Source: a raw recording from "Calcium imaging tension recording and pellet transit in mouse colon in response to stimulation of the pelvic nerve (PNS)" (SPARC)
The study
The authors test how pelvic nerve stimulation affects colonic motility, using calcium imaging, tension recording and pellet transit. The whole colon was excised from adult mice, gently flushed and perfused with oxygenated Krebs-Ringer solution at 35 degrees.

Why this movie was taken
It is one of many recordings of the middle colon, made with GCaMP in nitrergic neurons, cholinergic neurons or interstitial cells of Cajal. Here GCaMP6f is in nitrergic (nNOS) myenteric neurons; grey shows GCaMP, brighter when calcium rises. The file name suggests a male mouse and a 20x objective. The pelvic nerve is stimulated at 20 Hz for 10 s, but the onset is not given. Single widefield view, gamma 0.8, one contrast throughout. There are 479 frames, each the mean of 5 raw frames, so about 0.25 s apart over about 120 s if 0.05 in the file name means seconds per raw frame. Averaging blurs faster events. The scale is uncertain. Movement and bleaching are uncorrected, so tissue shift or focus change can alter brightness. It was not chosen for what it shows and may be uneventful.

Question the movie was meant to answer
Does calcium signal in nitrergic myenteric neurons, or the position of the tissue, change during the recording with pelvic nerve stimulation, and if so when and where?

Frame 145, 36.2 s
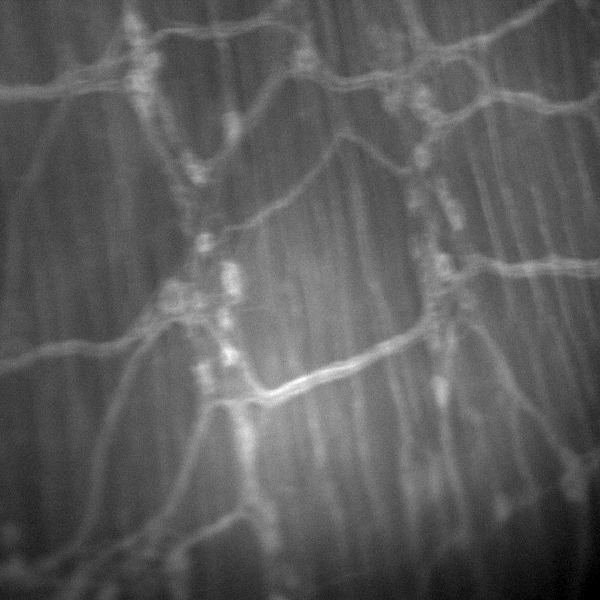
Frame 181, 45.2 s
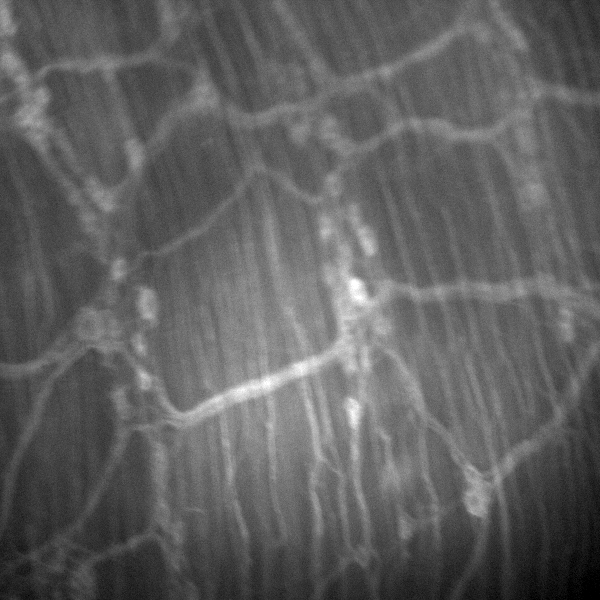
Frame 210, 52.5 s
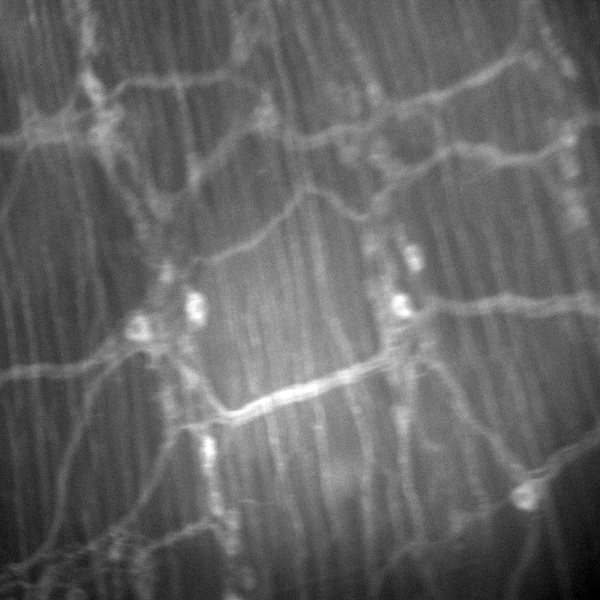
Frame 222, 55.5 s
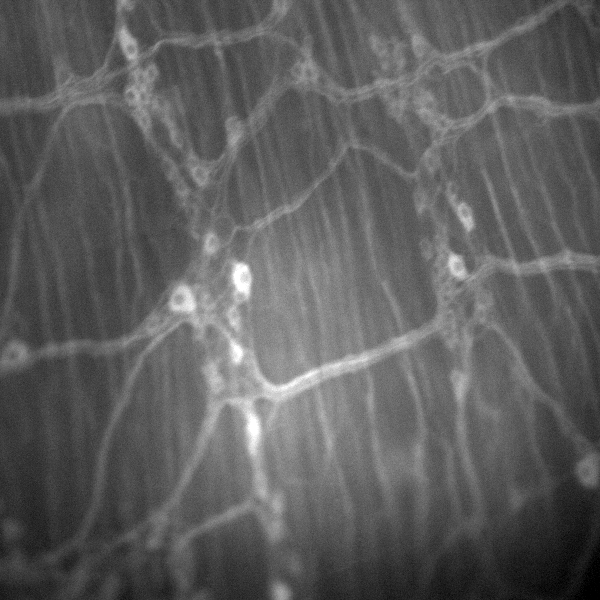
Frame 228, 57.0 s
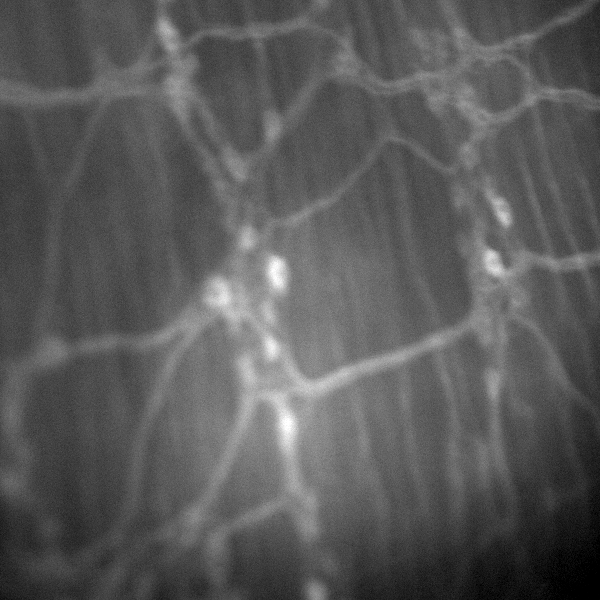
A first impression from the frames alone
Named small neurons dim while their large neighbours are active, then regain brightness. Frames: the uppermost small soma has a bright rim at 20.3 and 27.4 s, is a dull ring at 51.2, 54.7 and 68.5 s, and is brighter again at 85.6–92.4 s. At 20.3, 54.7 and 85.6 s it lies at nearly the same place in the field, so uneven light is a weak explanation. The second chain soma and the soma pair also look subdued at 54.7 s. Established knowledge from earlier notes: many nitrergic neurons are reported to fall silent in contraction. Inference: these may be tonic inhibitory motor neurons switched off, which would release the muscle. It already looks weaker at 36–41 s, so part may be focus or an earlier start.

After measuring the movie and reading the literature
A few small nitrergic neurons may dim during contraction
Most of the dimming seen by eye comes from the colon wall sliding through uneven light, but in one contraction four of six named small nitrergic cells still measure about 20% dimmer after correction, a small effect that depends on background subtraction and fits already published "off" neurons.

What could not be tested comes first. No other movie gave matched frames during its contraction, the loss of 1 Hz flicker could not be measured, and the dimming shrinks to a few percent when no background is subtracted.

The colon wall contracts in this movie and a set of large nitrergic neurons is bright by frame 205. The reader proposed that small neighbours, above all the uppermost soma of the central ganglion, dim at that time and later recover.

Most of what the eye sees is not calcium. In quiet periods the uppermost soma already changes about 1.7-fold with its place in the field, and it is a dull ring in quiet frames 33, 50 and 450. That meets part of the reader's own refutation test.

A smaller effect may survive. Against quiet frames matched for position and local sharpness, four of six named small somata measure 0.76-0.83 in frames 203-222; the third chain soma is low but clipped, and one of the pair does not dim. The four stay low whether the comparison frames come from before or after the contraction. The same measurement finds the visible activation of the large cells (1.60 and 2.74), and quiet blocks put the uppermost soma at 0.93-1.12. By frames 351-360 it is back to 0.98, which excludes bleaching.

I do not extend this to the whole field. Eleven of 26 somata fall below 0.9 and eight rise above 1.2 with local sharpness matching, one of the eleven being a tracking slip. The group difference from nerve trunks is p=0.0035 once brightened cells are left out, but p=0.07 with later comparison frames, p=0.38 without background subtraction, and absent when all cells are kept (p=0.13-0.92). Some quiet windows also differ, in the opposite direction, and one has 7 of 27 somata below 0.9. A shape-based split found nothing. After the contraction in two other movies, somata were no dimmer than trunks.

The best reading is that the residual in these few cells reflects known "off" neurons. A paper very likely from this study reports that about 53% of nitrergic neurons cease their low-amplitude activity during contraction while about 40% switch on (PMC11937701); an earlier one shows both classes (PMC4639702). Background estimation and soma depth or shape remain live rivals, and I put a real calcium fall at about 0.55. That the cells are inhibitory motor neurons releasing the muscle is inference. Nothing clearly new is left.

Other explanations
Uneven light plus wall movement: about 0.95 as main cause of the raw impression; about 0.15 as cause of all, since matched frames still differ.

Background estimate: local background rises about 5-7%. If this is haze lying over soma and surround alike, subtraction is right; if fibres crowd into the surround as tissue compresses, subtraction exaggerates the fall. Raw ratios 0.93-1.02 leave this open. About 0.25 as cause of most of the residual.

Focus, tilt or reshaping of small somata: local-sharpness matching shrinks the effect only slightly (T 0.79 to 0.82), but rim shape at 203-219 differs from quiet. About 0.2.

Bleaching: T is back to 0.98 by 351-360, so rejected for T; about 0.02.

Averaging, display and clipping: means of 5 raw frames cannot make a 5 s dimming, but blur the 1 Hz flicker. Gamma was inverted, but an unknown black level could alter the percentage. Clipping hides change in the third chain soma. Widefield projection mixes depths and is the route for the haze and focus rivals.

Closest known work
PMC11937701, opened in passages: nearest. Same: middle colon, nNOS-GCaMP6f, many neurons off while others, including large ones, are on during contraction. Differs: cessation of roughly 1 Hz transients in movement-tracked traces, against a sustained brightness fall here. What is left as new is at most that the sustained fluorescence of some cells falls by about 20% in a PNS contraction.

PMC4639702, opened in passages: in a spontaneous colonic migrating complex two nNOS-GCaMP3 neurons shown fall silent and two switch on, read as inhibitory motor neurons and interneurons. Differs: GCaMP3, spontaneous.

PMC6416298, not opened (abstract): tonic nitrergic inhibition acts through interstitial cells; background only.

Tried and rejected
My first field-wide result (19 somata at 0.81 vs 20 trunk points at 1.00, p=4e-5) excluded brightened cells from one group only; with the same cut on both groups and stricter tracking it is p=1.4e-4, weakening to 0.0035 with local sharpness and 0.07 with later references. In a check cells (246,450) and (155,115) were mistracked or inconsistent with; stricter tracking drops the second but not the first.

Automatic blob/line split: no difference. Warped difference maps: a check gave no output; a check shows large activated cells, while small-cell change is mixed with position-dependent light, and no clear fall of T against frames 448-452. Flicker: T falls from 4-6% to about 2% at frames 200-221, but L1, L2 also look smoother at 213-221, and no clean 1 Hz peak. The a check soma group was chosen after seeing ratios, so is used for timing only; it also gave an erratic 1.19 (IQR 0.64-1.33) at frames 314-322, in poor focus, and trunks at 1.11 at 205-210. Movie 0523 tracking was lost in a check and redone after the contraction in a check.

